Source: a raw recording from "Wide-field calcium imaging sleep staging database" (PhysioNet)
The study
The collection holds GCaMP recordings of 12 mice at 16.81 Hz, each 10 s epoch scored by the authors as wake, NREM sleep, REM sleep or artefact, for work on sleep staging. This is one minute from one mouse, Ms2. It was picked to include a change of scored state if there was one, not for any particular activity, so it may be uneventful.

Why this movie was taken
It shows live widefield calcium imaging of the whole dorsal cortex; single cells are not resolved. The front of the brain appears to be up. Mid-grey is baseline, white +1.3%, black -1.3%; outside the brain is black. One contrast is used throughout. The authors' scores are NREM for 0-30 s, awake for 30-40 s and NREM for 40-60 s. No stimulus is mentioned. The 504 frames cover 0 to 60 s (about 0.12 s apart), each the mean of two, enlarged 4-fold. The whole-brain mean appears to have been removed, so shared slow waves are hidden and regions can look opposed. Scale not recorded.

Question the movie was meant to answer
How does the spatial pattern of cortical calcium signal vary over the minute, and does it differ between epochs scored differently?

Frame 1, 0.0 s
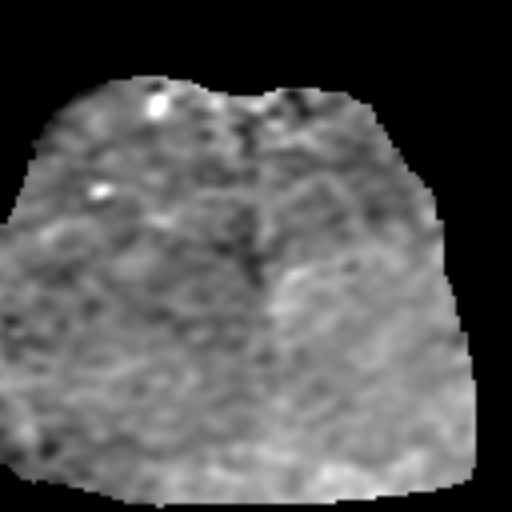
The dorsal cortex of this mouse carries GCaMP, which brightens when calcium enters active neurons, so each point sums the spiking and synaptic drive of many cells plus their neuropil. From front to back the sheet should hold frontal and motor areas, somatosensory cortex to the sides, retrosplenial cortex along the midline and visual cortex behind. Callosal and thalamic connections normally tie matching areas of the two hemispheres together. In NREM sleep, cortical neurons generally alternate between depolarised, firing up states and silent down states, often as travelling slow waves; on waking, neuromodulators such as acetylcholine and noradrenaline break up that rhythm. The recording asks whether regional patterns follow that switch.

The mouse is scored as NREM here, and its cortex shows only modest regional differences. Posterior cortex, more so in one hemisphere, sits slightly above baseline, while medial cortex near mid-length dips below it, so activity is probably a little higher posteriorly than the cortical average. With the whole-brain mean removed, this cannot tell an up state from a down state. Two compact bright spots in one frontal hemisphere lack mirror partners and may reflect vessels or surface blemishes rather than local firing. One frame cannot reveal a wave.

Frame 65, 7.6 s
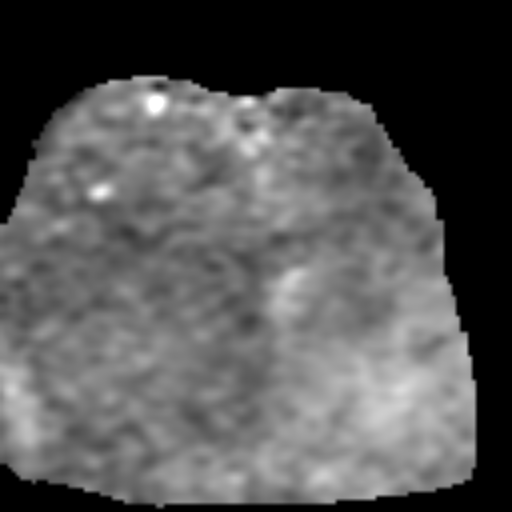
Still scored NREM, the cortex swings its balance of activity from posterior to frontal areas. The posterior cortex of one hemisphere stays above the brain average for most of the interval. At 4.3 s probable parietal cortex rises on both sides, to about 0.3-0.5%, and by 5.1-5.2 s that rise has gone while medial frontal and motor cortex brighten on both sides of the midline. Medial somatosensory cortex then sinks bilaterally to about -0.5% by 5.6 s, recovering by about 7 s in one hemisphere only. By 7.6 s the frontal rise has mostly faded.

These bilateral changes suggest that callosally linked networks were depolarised together, and the somatosensory low may be a local down state. The parietal and frontal peaks lie about 0.8 s apart, but the cortex between them does not brighten in turn, so no travelling wave is seen. Because the mean is removed, part of the opposition may be only relative. The narrow bright strip along the midline could instead be blood volume change in the sagittal sinus. The two frontal spots hold their places, favouring vessels or surface features over firing, but a crescent beside the midline nearly vanishes as somatosensory cortex sinks, so it partly follows the local signal. The lasting hemispheric asymmetry may be partly non-neuronal.

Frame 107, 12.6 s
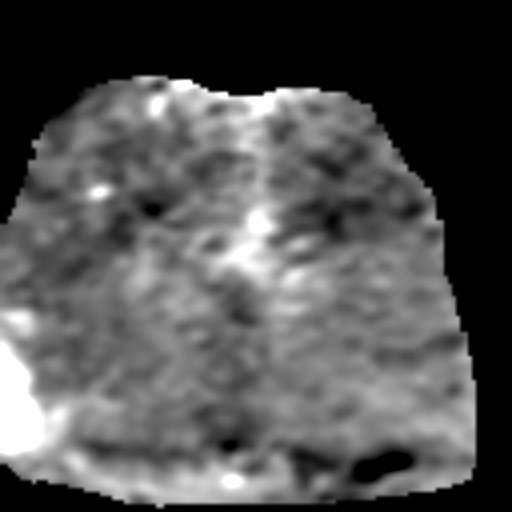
While still scored NREM, the cortex shifts its balance toward posterior areas in at least two pulses, opposite to the earlier frontal episode. Probable visual cortex of one hemisphere is already rising at 7.9 s and peaks near 0.9% at 8.5 s, while motor and somatosensory cortex on both sides drops below the brain average. The posterior signal roughly halves by 9.4 s, then returns at 9.7-9.9 s with parietal cortex raised on both sides, and subsides by about 11 s. The sensorimotor deficit outlasts both pulses, is deepest in the opposite hemisphere between about 10 and 11.3 s, and weakens by 11.8 s. This probably reflects posterior-weighted up states with sensorimotor cortex relatively hyperpolarised, though removing the mean could exaggerate the opposition. Since the posterior asymmetry swells and subsides, it cannot be wholly a fixed surface feature.

From 12.4 s the pattern changes abruptly: by 12.6 s one posterolateral margin saturates, a dark patch appears at the opposite posterior edge, and the midline brightens near mid-length. These sharp, edge-hugging changes without mirror partners suggest a twitch or brief arousal displacing brain and vessels, perhaps with a blood volume change, rather than cortical firing. The score records no waking.

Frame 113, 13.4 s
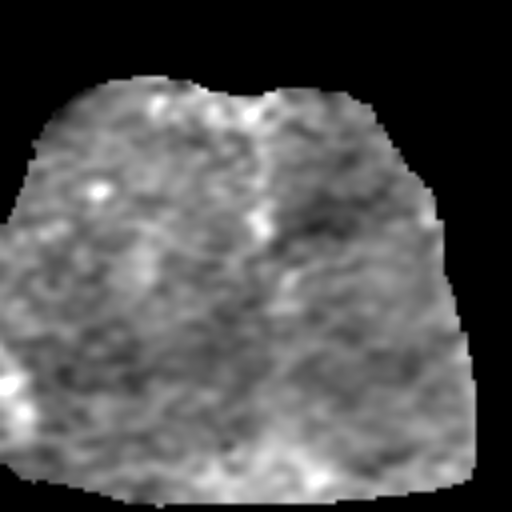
The cortex relaxes from the abrupt disturbance while the mouse is still scored NREM. The midline patch near mid-length loses most of its excess by about 13.0 s, leaving a narrow strip, while the saturated posterolateral margin and its dark counterpart at the opposite posterior edge shrink more slowly in place, with residues still present at 13.4 s. Nothing travels across the sheet, so this is not a visible propagating slow wave.

Such a graded decline over several hundred milliseconds weakens my suggestion of displacement alone, since calcium unbinding from GCaMP or vessels returning to resting volume could also produce it. Still, the sharp one-sided edges make a purely neuronal event doubtful.

Frontal-motor cortex in one hemisphere stays below the brain average while the other side recovers, so the hemispheres are unevenly balanced. From 13.0 s, the posterior edge around the midline brightens broadly, which could be posterior retrosplenial or visual cortex activity, or blood in the venous sinuses nearby.

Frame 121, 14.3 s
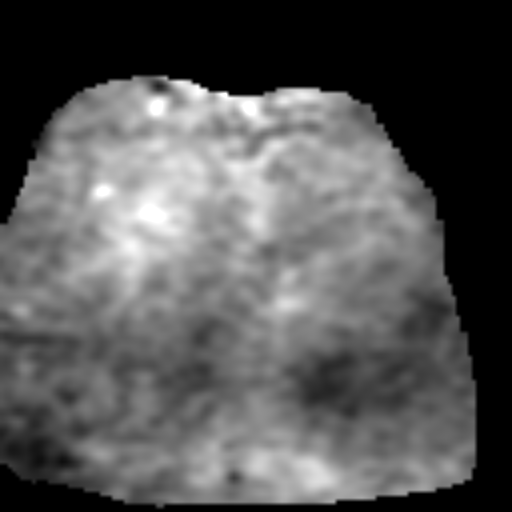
The sensorimotor cortex of one hemisphere builds up a local rise in activity while the mouse is still scored NREM. Having just regained the brain average at 13.4 s, it climbs steadily by about 1.2% over the next 0.9 s, from a diffuse patch probably across the motor-somatosensory border to a core near saturation by 14.2-14.3 s, with a softer halo reaching into frontal cortex. It grows largely in place, which fits neurons entering a depolarised up state together, with GCaMP smoothing the onset. Because the climb continues the recovery from the disturbance, a brief arousal or movement might have triggered it. The opposite frontal cortex loses its earlier deficit and brightens slightly, but shows no matching focus, so this is probably a local slow wave with weak callosal recruitment.

Meanwhile the opposite hemisphere's posterior cortex, probably visual or parietal, sinks steadily further below average. It may be falling silent, or the mean removal may be offsetting the frontal rise.

The saturated posterolateral margin fades away by about 14.2 s, ending the earlier disturbance, and the adjacent posterior corner turns dark. The posterior midline stays bright, so its signal probably has a separate, perhaps venous, source.

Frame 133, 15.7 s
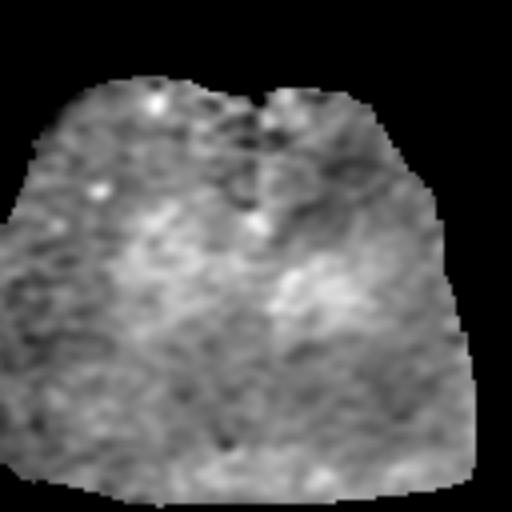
The local up state in one hemisphere's sensorimotor cortex ends, and activity shifts to a bilateral pattern near mid-length, still under the NREM score. The focus peaks at 14.4-14.7 s and then declines steadily, halving by about 15.4 s and fading further to 15.7 s. This probably reflects neurons falling silent over several hundred milliseconds, with calcium clearance and GCaMP unbinding smoothing the decay.

As it fades, medial cortex of the opposite hemisphere, probably trunk or hindlimb somatosensory, brightens from about 15.0 s and widens laterally by 15.5 s. At 15.6 s the matching medial cortex on the first side jumps up with it, just behind the old focus, and both stand near 0.5-0.65% at 15.7 s. A joint rise within about a tenth of a second fits shared callosal or thalamic drive, though nothing visibly crosses between them. The frontal cortex ahead of the newer patch sinks below average.

The posterior deficit is deepest around 14.6-15.0 s and lifts as the focus collapses, which fits an offset from mean removal as well as real silence. The posterior edge also peaks near 15.0 s and then fades, which weakens my case for a separate venous source.

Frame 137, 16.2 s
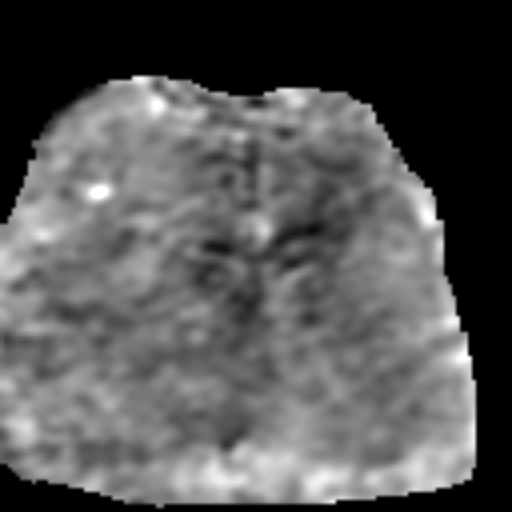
The bilateral up state in probable somatosensory cortex ends and gives way to a deficit on both sides, still under the NREM score. Both mid-length patches halve or more by 15.8-15.9 s and fall from about 0.5-0.6% above the brain average to 0.2-0.3% below it by 16.1-16.2 s. This shared drop within about 0.4 s suggests that the two sides fell silent together, as callosally coupled areas might in a down state, though mean removal could exaggerate it.

From 16.0 s, sharp dark branches with paler edges flank the midline near mid-length and persist, resembling veins draining into the sagittal sinus. Branches laid out much the same way were present in the sensorimotor deficit near 10.7 s but not in the abrupt disturbance at 12.6 s. They probably come back with the low state, as vessels that follow the brain mean differently from tissue or through a small repeatable change in blood volume or position, and do not by themselves show a twitch.

One hemisphere's lateral margin and the posterior edge brighten as sensorimotor cortex falls, which mean removal could produce without a venous or movement change. A black patch at the anterior midline is gone by 16.1 s, too brief to be a lasting neuronal event.

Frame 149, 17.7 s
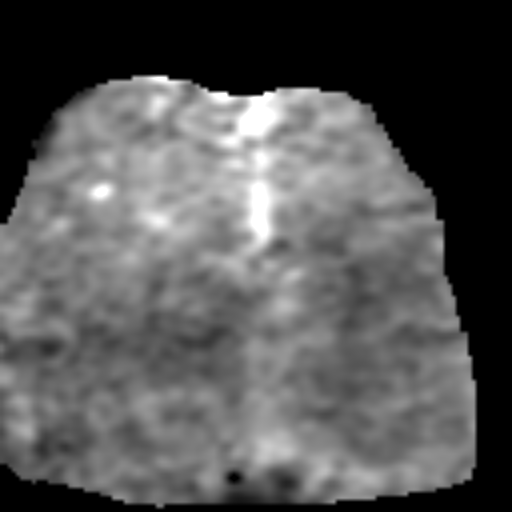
The cortex passes through a sensorimotor low and then tips its relative activity toward the front, still under the NREM score. Medial somatosensory cortex is lowest on both sides, near -0.4%, around 16.5-16.7 s. The dark, pale-edged branches beside the midline are strongest at the same time, weaken by 17.2 s and are almost gone by 17.4 s, and the bright lateral margin fades with them. Such a fine pattern lifting together with the deficit links it to that low state, through vessels or slight position change, more than to an isolated twitch.

From 17.2 s, frontal and motor cortex brighten diffusely on both sides while mid-length and posterolateral cortex stays below average. This probably resembles the earlier frontal-weighted up state, though mean removal may create part of the opposition. By 17.7 s the sensorimotor cortex of the hemisphere with the frontal spots is pulling ahead of the other side.

The midline strip starts as a spot near mid-length, lengthens forward by 16.9 s and saturates by 17.7 s. Its narrow course suggests the sagittal sinus: less blood would absorb less light, but residual displacement is possible. A dark patch develops at the posterior midline from 16.9 s, as the posterior edge falls; it could be venous or an offset from the frontal rise.

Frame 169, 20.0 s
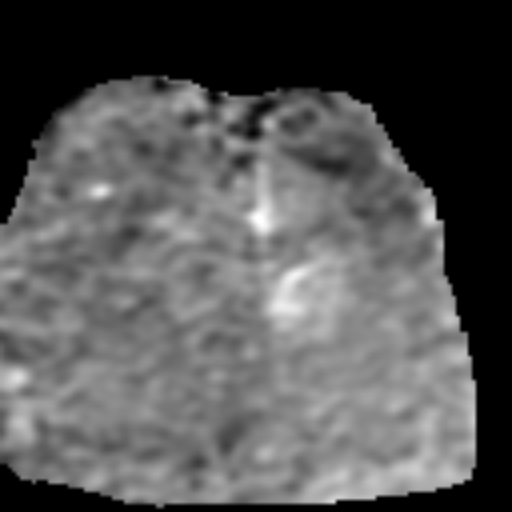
Still scored NREM, the cortex turns the diffuse frontal rise into a local, mainly one-sided event. The core in one hemisphere's sensorimotor cortex is already above 0.9% by 17.9 s and holds near 1% until 18.8 s, within a broad halo reaching toward the midline. Around 18.4 s medial somatosensory cortex joins on both sides for about half a second, at roughly a third of that strength, while posterior cortex on both sides sinks below average. This probably reflects a sustained local up state with brief bilateral recruitment. The signal contracts from 18.8 s, reaches the brain average by about 19.7 s and is below it by 20.0 s, consistent with neurons falling silent and calcium clearing.

As it fades, frontal cortex drops below average on both sides, further in the opposite hemisphere, and that hemisphere's posterior margin brightens from 19.2 s, though mean removal may contribute to both. By 20.0 s its medial cortex shows a soft rise around a sharp crescent, possibly renewed somatosensory activity beside a vessel.

The midline strip fades to a spot and then partly lengthens again, while dark specks replace the bright anterior midline. These sharp changes more likely reflect blood volume or slight movement than firing.

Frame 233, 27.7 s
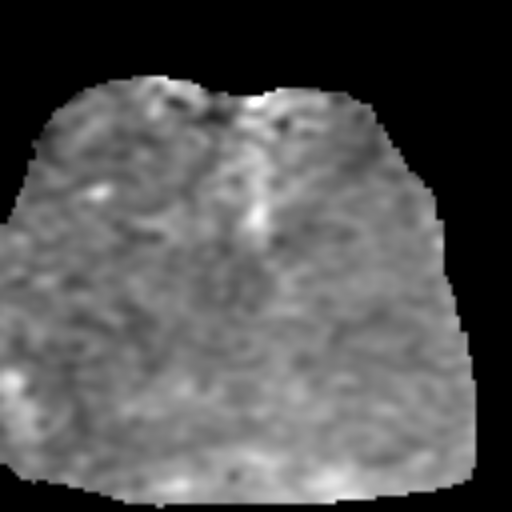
The cortex keeps swinging its relative activity between front and back while the mouse is still scored NREM. At 21.4 s frontal and motor cortex brighten on both sides. By 22.5 s the signal is concentrated in the frontal and sensorimotor cortex of the hemisphere with the frontal spots, probably a local up state within a broader frontal one.

The balance then reverses: posterior cortex of the opposite hemisphere rises to about 0.5% at 23.0 s, returns close to average at 24.7-24.9 s and peaks again at 26.1 s, joined by its medial somatosensory cortex, with frontal cortex low on both sides by then. Separate rises about 3 s apart fit repeated up states better than a steady blood volume shift. By 27.7 s the hemispheres are nearly even, with mild rises at the anterior midline and posterior edge.

The midline strip nearly vanishes at 23.9 s, when dark branches reappear beside it, and has returned by 25.2 s without a frontal rise, supporting a vascular or movement source. The crescent brightens with surrounding cortex and nearly vanishes at 26.8 s, so it partly follows the local signal. The two frontal spots lose more than half their excess between 20 and 27 s, so they are not fixed surface marks and may reflect slow drift of vessels or position.

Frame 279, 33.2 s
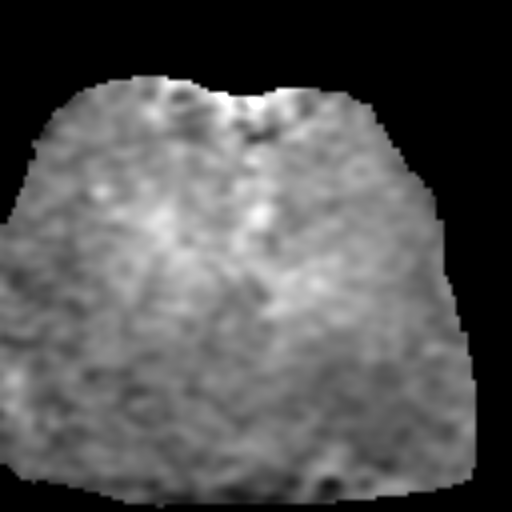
The somatosensory cortex becomes active on both sides before the score changes from NREM to awake at 30 s, and medial somatosensory cortex then stays above visual cortex without a break from 27.8 s to the end of this interval. Paired medial patches, probably hindlimb and trunk areas, rise by 28.3-28.6 s, stronger in the hemisphere without the frontal spots. They weaken by 29.5 s and return by 30.2 s. Just after the score changes, frontal and lateral sensorimotor cortex on both sides dips to about -0.3% at 30.7-31.2 s while that hemisphere's medial patch stays raised. By 33.2 s the sensorimotor rise is broad and bilateral, and posterior cortex on both sides is about 0.3% below average. Before 30 s this could be a bilateral up state; afterwards, body movement and sensory feedback on waking could drive the same areas, but no behaviour is shown. A 10 s score cannot time the transition exactly, and removing the mean hides any global change.

Fine oblique streaks and brighter lateral margins accompany the dip, as they did earlier dips in NREM, so they do not mark arousal by themselves. The posterior edge fades from 31.4 s and is dark by 33.2 s as sensorimotor cortex rises; this gradual mirror change is explained by mean removal at least as well as by veins or movement. The midline spot persists throughout, so it does not track the state score.

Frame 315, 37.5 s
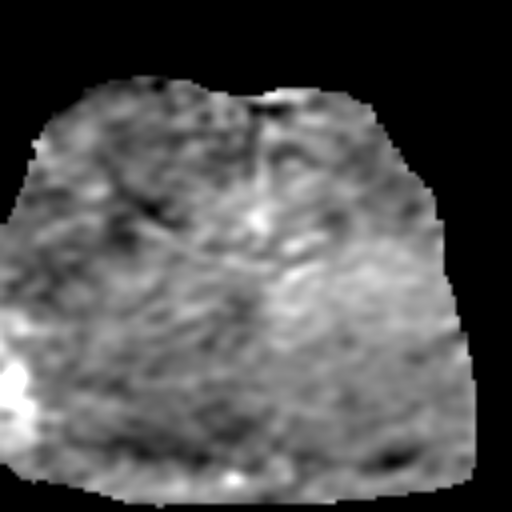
While the mouse is scored awake, its sensorimotor activity becomes one-sided before an abrupt disturbance starts at about 36.8 s. The rise in the hemisphere with the frontal spots fades between 33.9 and 35.3 s, whereas the opposite medial somatosensory patch, probably hindlimb or trunk, stays above about 0.3% and peaks near 35.0 s. It is raised continuously for over 3 s, outlasting the brief NREM foci, so sustained sensory or motor drive in wake is plausible, though slow blood volume change could contribute. Posterior cortex, probably visual, is below average on both sides; mean removal may deepen this.

At 36.9-37.0 s the midline near mid-length and the somatosensory cortex beside it brighten within about a tenth of a second, to about 0.8% in the hemisphere without the spots, and opposite sensorimotor cortex drops to -0.5% by 37.1 s. One posterolateral margin saturates, much as at 12.6 s, and dark branches with pale edges cross frontal-motor cortex, suggesting that brain and vessels shifted with body movement. The diffuse somatosensory part decays over about 0.4 s and spreads laterally, as a calcium response to movement might: in other mice, facial movements in wake go with raised somatosensory and motor signals (PMC9653484). With no behaviour recorded and vessels disturbed, the neuronal reading stays uncertain.

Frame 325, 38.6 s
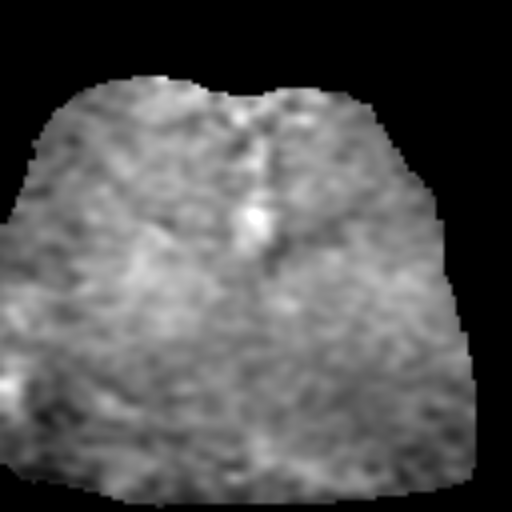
The brain or its vessels shift sharply a second time and then settle back while the mouse is scored awake, leaving activity slightly raised in sensorimotor cortex on both sides. By 37.7 s the midline near mid-length saturates again, a black patch deepens in one frontal-motor area, and the posterior edge opposite the bright margin turns black. The midline patch shrinks to a spot by 37.8 s and partly re-expands by 38.1 s, probably too fast for calcium clearance alone and more like brief movement. The margin and dark patches fade over about 0.8 s, so a slower blood volume change may contribute. The layout closely matches 12.6 s, which strengthens the case for an unscored twitch or arousal there.

Diffuse somatosensory signal re-emerges beside the dark branches by 37.7 s, joins the rise already present opposite, and outlasts the disturbance through 38.6 s. This favours some real cortical activity, perhaps sensory feedback from movement, though no behaviour is shown and mean removal may exaggerate it against the darker posterior corners.

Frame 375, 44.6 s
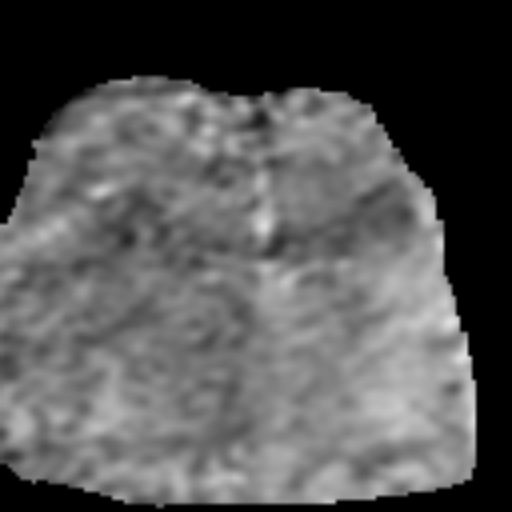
The mouse's cortex shows one of its strongest front-to-back contrasts so far at 39.6 s, just before the score returns from awake to NREM. Frontal and sensorimotor cortex rise to about 0.7-0.9% in the hemisphere with the frontal spots and only about 0.2-0.3% opposite, while posterior cortex falls below average. Motor output and sensory feedback could drive this in wake, but it resembles the earlier frontal-weighted NREM events, so the pattern alone does not identify the state. The black posterior edge and saturated anterior midline may add a vascular or movement component or an offset from mean removal.

The rise carries on across the score change, still near 0.8% at 40.4 s and about half that by 41.4 s, so the boundary at 40 s leaves no visible mark. It then gives way to medial somatosensory cortex opposite at 41.4-41.9 s, which rises again and spreads toward its lateral cortex at 43.7-44.3 s, perhaps as separate local up states. Somatosensory cortex, above visual cortex without a break since 27.8 s, loses that lead at 44.4 s. By 44.6 s a band of sensorimotor cortex is low on both sides while that hemisphere's posterolateral cortex is raised. Mean removal may exaggerate this reversal, and the bright margins and oblique streaks again accompany a sensorimotor low.

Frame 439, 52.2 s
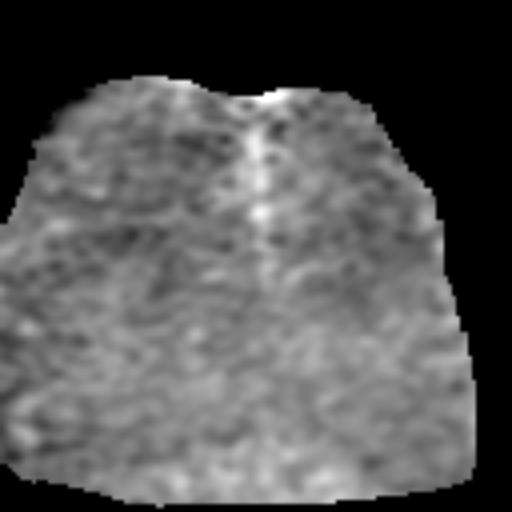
Back under the NREM score, the cortex evens out and then swings twice to a strong posterior-over-sensorimotor contrast. The sensorimotor deficit is deepest near 45.2 s and has gone by about 46.6-47.1 s. Medial somatosensory cortex is raised at 48.1-48.8 s, to about 0.5-0.7% in the hemisphere without the frontal spots and only 0.1-0.2% opposite, probably an up state with weak bilateral recruitment. As it wanes, parietal and then visual cortex brightens on both sides by 49.1 s while frontal and sensorimotor cortex sinks, a first low near 49.5 s. The hemisphere without the spots partly recovers at 50.2 s, mostly in lateral somatosensory cortex, before a deeper low at 50.9 s, especially in the hemisphere with the spots, with paired posterior patches raised; by 52.2 s little remains.

Sensorimotor neurons falling silent in two successive down states while posterior networks stay depolarised would fit, though mean removal may exaggerate the opposition. Increased blood volume after the 48.4 s rise could also darken the band, but a partial recovery between two lows and the forward, opposite-hemisphere position of the deepest part make this less convincing. The midline strip lengthens and saturates as the contrast fades, again favouring a separate vascular or movement source.

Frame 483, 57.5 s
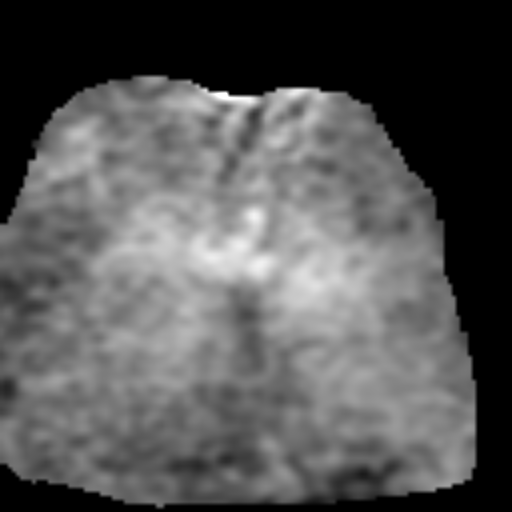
Still under the NREM score, the cortex moves from a one-sided rise through a sensorimotor deficit to a broad bilateral rise. At 54.0 s medial somatosensory cortex around the crescent brightens and extends posterolaterally, while opposite frontal and lateral cortex falls below average, probably a local up state. By 54.9 s sensorimotor cortex is low on both sides, deepest opposite that rise, consistent with a down state. The difference has mostly gone by 55.7 s. Paired sensorimotor signals return at 56.7 s and broaden by 57.5 s, fitting a shared up state through callosal or thalamic coupling.

The irregular bright patch bridging the midline, with dark, pale-edged branches ahead, probably includes vessel or movement signal. The dark strip behind could be blood in the sinus or relatively quiet retrosplenial cortex.

The posterior edge is bright during the sensorimotor low and dark during the later rise, so mean removal may explain some reversals I called venous or movement-related. This bilateral rise resembles the one during wake at 33.2 s, so the pattern alone does not separate the states.

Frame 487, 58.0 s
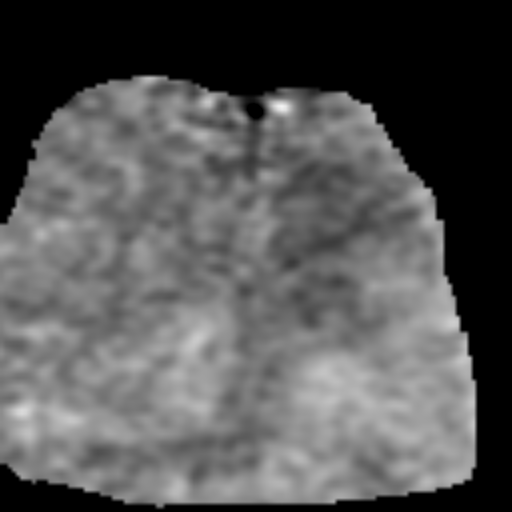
The cortex shifts its relative activity from sensorimotor to posterior areas within about 0.4 s, still under the NREM score. The bilateral sensorimotor rise is strongest at 57.6 s, when the softer patches extending behind it, probably into parietal cortex, are already visible. The sensorimotor part weakens by 57.7 s, while the patches farther back persist. By 58.0 s probable parietal-visual cortex is raised on both sides and frontal-motor cortex in one hemisphere has fallen below average.

This order fits an up state spreading backward. Waves running from somatosensory to visual cortex are one of the repeated slow-wave patterns in anaesthetised mice, where waves running forward occur too (PMC5401891). Since posterior cortex was partly active before the front faded, though, staggered local decay or mean removal could also produce it, and no clear wavefront crosses the sheet. The dark posterior edge lightens as the sensorimotor signal drops, again consistent with mean removal.

The midline spot saturates and then fades, while the anterior margin flips from saturated to black between 57.6 and 57.7 s, faster than blood volume usually changes, so slight movement is more likely.

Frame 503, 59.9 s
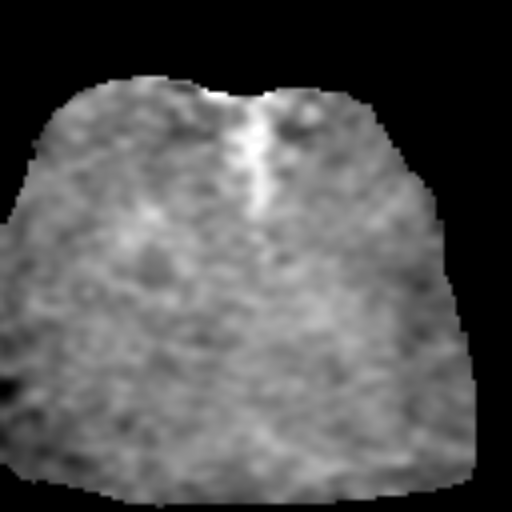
The mouse's sensorimotor cortex drops below the brain average on both sides and then recovers past it, still under the NREM score. The deficit deepens by 58.3 s, to about -0.7% in the hemisphere whose frontal cortex was already falling, persists through 58.9 s and has largely lifted by 59.5 s. This probably reflects a down state following the bilateral up state, although blood volume rising about a second after that activity could darken the same cortex.

Meanwhile the posterior signal shifts from parietal-visual patches to the posterior edge, which is brightest at 58.7 s and then shrinks to a medial remnant. Visual cortex peaking after parietal cortex keeps backward spread possible. The edge is weaker evidence: it brightens just as the sensorimotor deficit deepens, as in the lows near 51 and 55 s, so it may mirror the removed mean and need not be a wave arriving.

The midline spot lengthens forward into a saturated strip that outlasts the contrast, as at 52.2 s, again pointing to a vascular or movement source. By 59.9 s medial and one-sided lateral sensorimotor cortex stands about 0.3% above average again, with darker lateral margins, possibly the start of another up state. Across the minute, similar brief front-back contrasts occurred under both scores; what set the awake epoch apart was an unbroken lead of medial somatosensory over visual cortex, which began before that score and outlasted it.

